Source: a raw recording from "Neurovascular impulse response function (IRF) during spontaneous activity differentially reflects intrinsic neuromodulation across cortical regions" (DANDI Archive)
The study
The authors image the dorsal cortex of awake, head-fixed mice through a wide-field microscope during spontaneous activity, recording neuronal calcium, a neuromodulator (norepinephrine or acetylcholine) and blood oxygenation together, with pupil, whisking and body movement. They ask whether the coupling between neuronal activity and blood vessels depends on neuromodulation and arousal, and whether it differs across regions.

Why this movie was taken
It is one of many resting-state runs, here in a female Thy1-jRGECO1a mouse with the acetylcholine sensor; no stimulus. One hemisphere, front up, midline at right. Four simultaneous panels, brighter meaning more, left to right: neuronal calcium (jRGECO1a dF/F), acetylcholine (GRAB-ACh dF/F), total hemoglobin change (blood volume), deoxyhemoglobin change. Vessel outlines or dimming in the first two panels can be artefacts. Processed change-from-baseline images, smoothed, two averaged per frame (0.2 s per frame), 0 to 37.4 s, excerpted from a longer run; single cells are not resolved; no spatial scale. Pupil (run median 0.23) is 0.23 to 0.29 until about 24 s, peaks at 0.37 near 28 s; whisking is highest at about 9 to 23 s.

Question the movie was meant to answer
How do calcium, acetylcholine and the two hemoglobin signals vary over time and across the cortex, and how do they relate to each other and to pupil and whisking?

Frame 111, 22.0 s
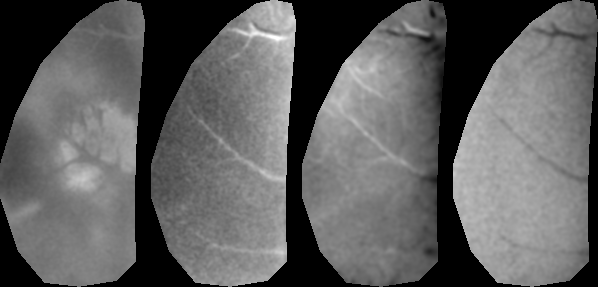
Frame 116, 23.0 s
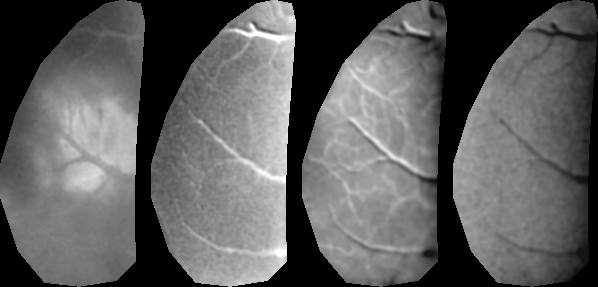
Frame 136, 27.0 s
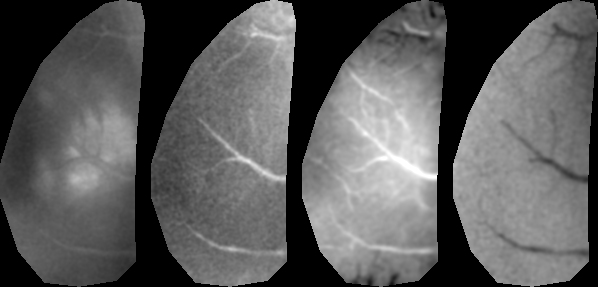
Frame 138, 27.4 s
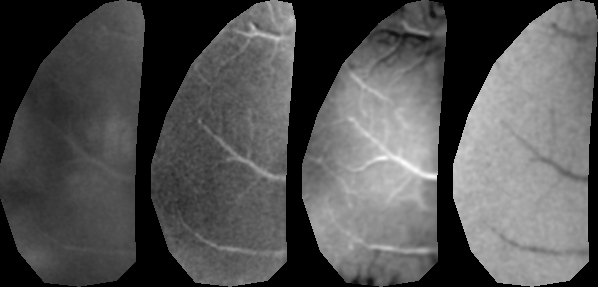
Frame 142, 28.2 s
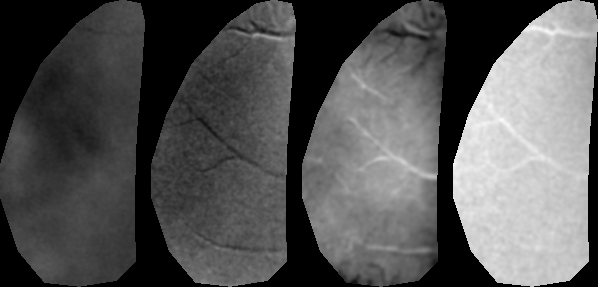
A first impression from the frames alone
Calcium, acetylcholine and oxygenation all collapse almost together, and posterior calcium undershoots. Seen: between 26.6 and 27.4 s the strong calcium patch nearly vanishes, GRAB-ACh falls hemisphere-wide and tissue deoxyhemoglobin climbs steeply. At 27.6 s posterior calcium is so low that part of it appears as a flat floor, although it was strongly active one second before. Established: the calcium indicator decays over a few tenths of a second, and oxygenation normally lags neuronal activity. Inference: one event, such as the end of a movement or active network inhibition, may terminate all three systems. Near-simultaneity and the undershoot also fit motion or an over-corrected hemoglobin absorption change.

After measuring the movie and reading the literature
Brain activity bout ends; blood oxygenation lags slightly
When a bout of brain activity ended in this awake mouse, the calcium signal switched off in about half a second while the acetylcholine-sensor and blood-oxygen signals took one to two seconds to settle, and the deep dip in calcium at the back of the brain lasted a single 0.2-second frame and rarely recurs at the ends of other bouts.

The cause of this event cannot be tested here: there is no movement, respiration, raw fluorescence or electrical recording at frame resolution. What can be tested is timing, extent and recurrence.

The third burst ends abruptly. Patch calcium drops from 12.0 to 1.4% in 0.4 s, the ACh-sensor signal falls and deoxyhemoglobin climbs, as the first reader said. They do not finish together: half-times are 26.94 s for calcium, 27.24 for ACh and 27.41 for HbR, and ACh loses ninety percent only by 28.36 s. Blood volume was already falling from 26.2 s, which a simple calcium-first sequence does not explain. The calcium decay is compatible with the sensor's published off-rate.

I then picked offsets from calcium alone. At 13 of 16 (10 of 13 in other movies) ACh falls and HbR rises, against 45% at random times. HbR follows calcium in 12 of 14, by a median 0.46 s. ACh follows in 10 of 14, about one frame, and the full order appears in only 7 of 16. So the supported statement is that active bouts end with all signals reversing and oxygenation usually lagging.

The posterior undershoot is one displayed frame, 2.7 SD below quiet activity, then a rebound and normal rest levels. Hemoglobin correction does not explain it: both hemoglobin panels are flat in that frame. Motion is unlikely but not closed, since a 0.16 px shift precedes it. Comparable dips follow 2 of 16 offsets and occur elsewhere in the same mouse, so I read it as a brief fluctuation.

Two cautions apply. HbR also rises frontally, where blood volume is flat and calcium changes little, which fits a systemic part. ACh change maps mirror HbR and its time course matches HbR at the offset, yet in quiet periods it follows calcium instead; some of its fall may be absorption.

Processing matters. Averaging two raw frames limits timing to 0.2 s, so lags of one frame are not resolved, and could blur or shorten the dip; smoothing would not create it. The display floor clips its depth. The excerpt holds three such offsets, and it was chosen for variable pupil, which favours bout transitions. Four panels derived from one sequential camera share motion and illumination errors.

Nearest known: cholinergic axons decline over 1-2 s when facial movement stops. Little is left as new. The source paper was not found.

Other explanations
1. Hemoglobin over-correction makes the undershoot: under 5%. At frame 139 one-frame posterior residuals are HbT -0.20 and HbR +0.03 uM against calcium -3.7%. The group's methods paper describes correcting green fluorescence; its use here is inferred. Against me for the slower changes: calcium change maps do carry hemoglobin-related vessel structure (local slopes -0.49 HbR, +0.47 HbT).
2. Motion or illumination makes the dip: about 10%. Against: regional, no edge doublets in the calcium residual, shift 0 for 139 to 140. For: shift 0.16 px at 138 to 139, above the p95 of 0.11, and ACh dips too (posterior -0.91, fifth lowest of 186). Needed test, raw registered frames, cannot be run.
3. Active inhibition or a silent (down-like) moment: about 15% for the dip. For: regional pattern and rebound. Against: 1 of 13 other offsets. Needs electrophysiology.
4. ACh fall partly hemoglobin absorption or red crosstalk: about 45% as a material contributor. For: ACh and HbR change maps r = -0.82 and -0.81; local slopes -0.54 and -0.53 predict all of the tissue change (-4.68 vs -4.49%; 5.04 vs 5.04%); smoothed ACh tracks HbR at R2 0.99 around the offset. Against: in quiet periods tissue ACh hardly follows HbR (R2 0.03 and 0.02) but follows calcium (0.78, 0.65). Reported red crosstalk is 3-9%, too small alone.
5. HbR rise partly systemic (breathing, circulation): about 45% as a contributor. HbR rises +5.9 uM frontally with HbT +0.1 and calcium only -2.3%; locomotion oxygenation is global and respiration-linked. Needs respiration.

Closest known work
Nearest: PMC10238096 (passages opened): cholinergic axons across dorsal cortex fall slowly over 1-2 s when facial movement stops. Same slow offset; differs in axonal calcium and no hemoglobin. Left as new: only this one example with calcium, ACh sensor and hemoglobin together, and the one-frame dip.
PMC11177117 (passages opened): same sensor pair plus hemoglobin; spontaneous calcium and ACh highly correlated; post-stimulus hemodynamic undershoot. No bout-offset analysis in passages read.
PMC10592480 (passages opened): wide-field neuronal and hemodynamic imaging; neural signals averaged at locomotion onset and offset. No acetylcholine or one-frame dip in passages read.
PMC6893036 (passages opened): global oxygenation tracks locomotion and breathing. No calcium or ACh imaging.
PMC11281783 (passages opened): cholinergic axons in visual cortex signal locomotion state, with onset and offset. One area, no oxygenation.
PMC6181368 (passages opened): Thy1-jRGECO1a half-decay 110-180 ms.

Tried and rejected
Strict simultaneity in this bout: rejected, although 5 of 14 offsets overall are within one frame for HbR. A fixed Ca, ACh, HbR order: not general, 7 of 16. Dip as a regular feature of bout ends: 2 of 16. Hemoglobin correction producing the dip: rejected. Lasting undershoot: rejected. Calcium decay too fast for the sensor: not supported. ACh as pure hemoglobin artefact: bout edges fit, quiet periods do not, so left open. Vein-versus-flank gain: unstable, not used. My first list of matching events was picked partly by outcome, so a check replaces it. Similar one-frame dips occur elsewhere: 4 in the same mouse's other run, as large or larger, and 2 in rec_16123975, the measured one (f105) smaller.

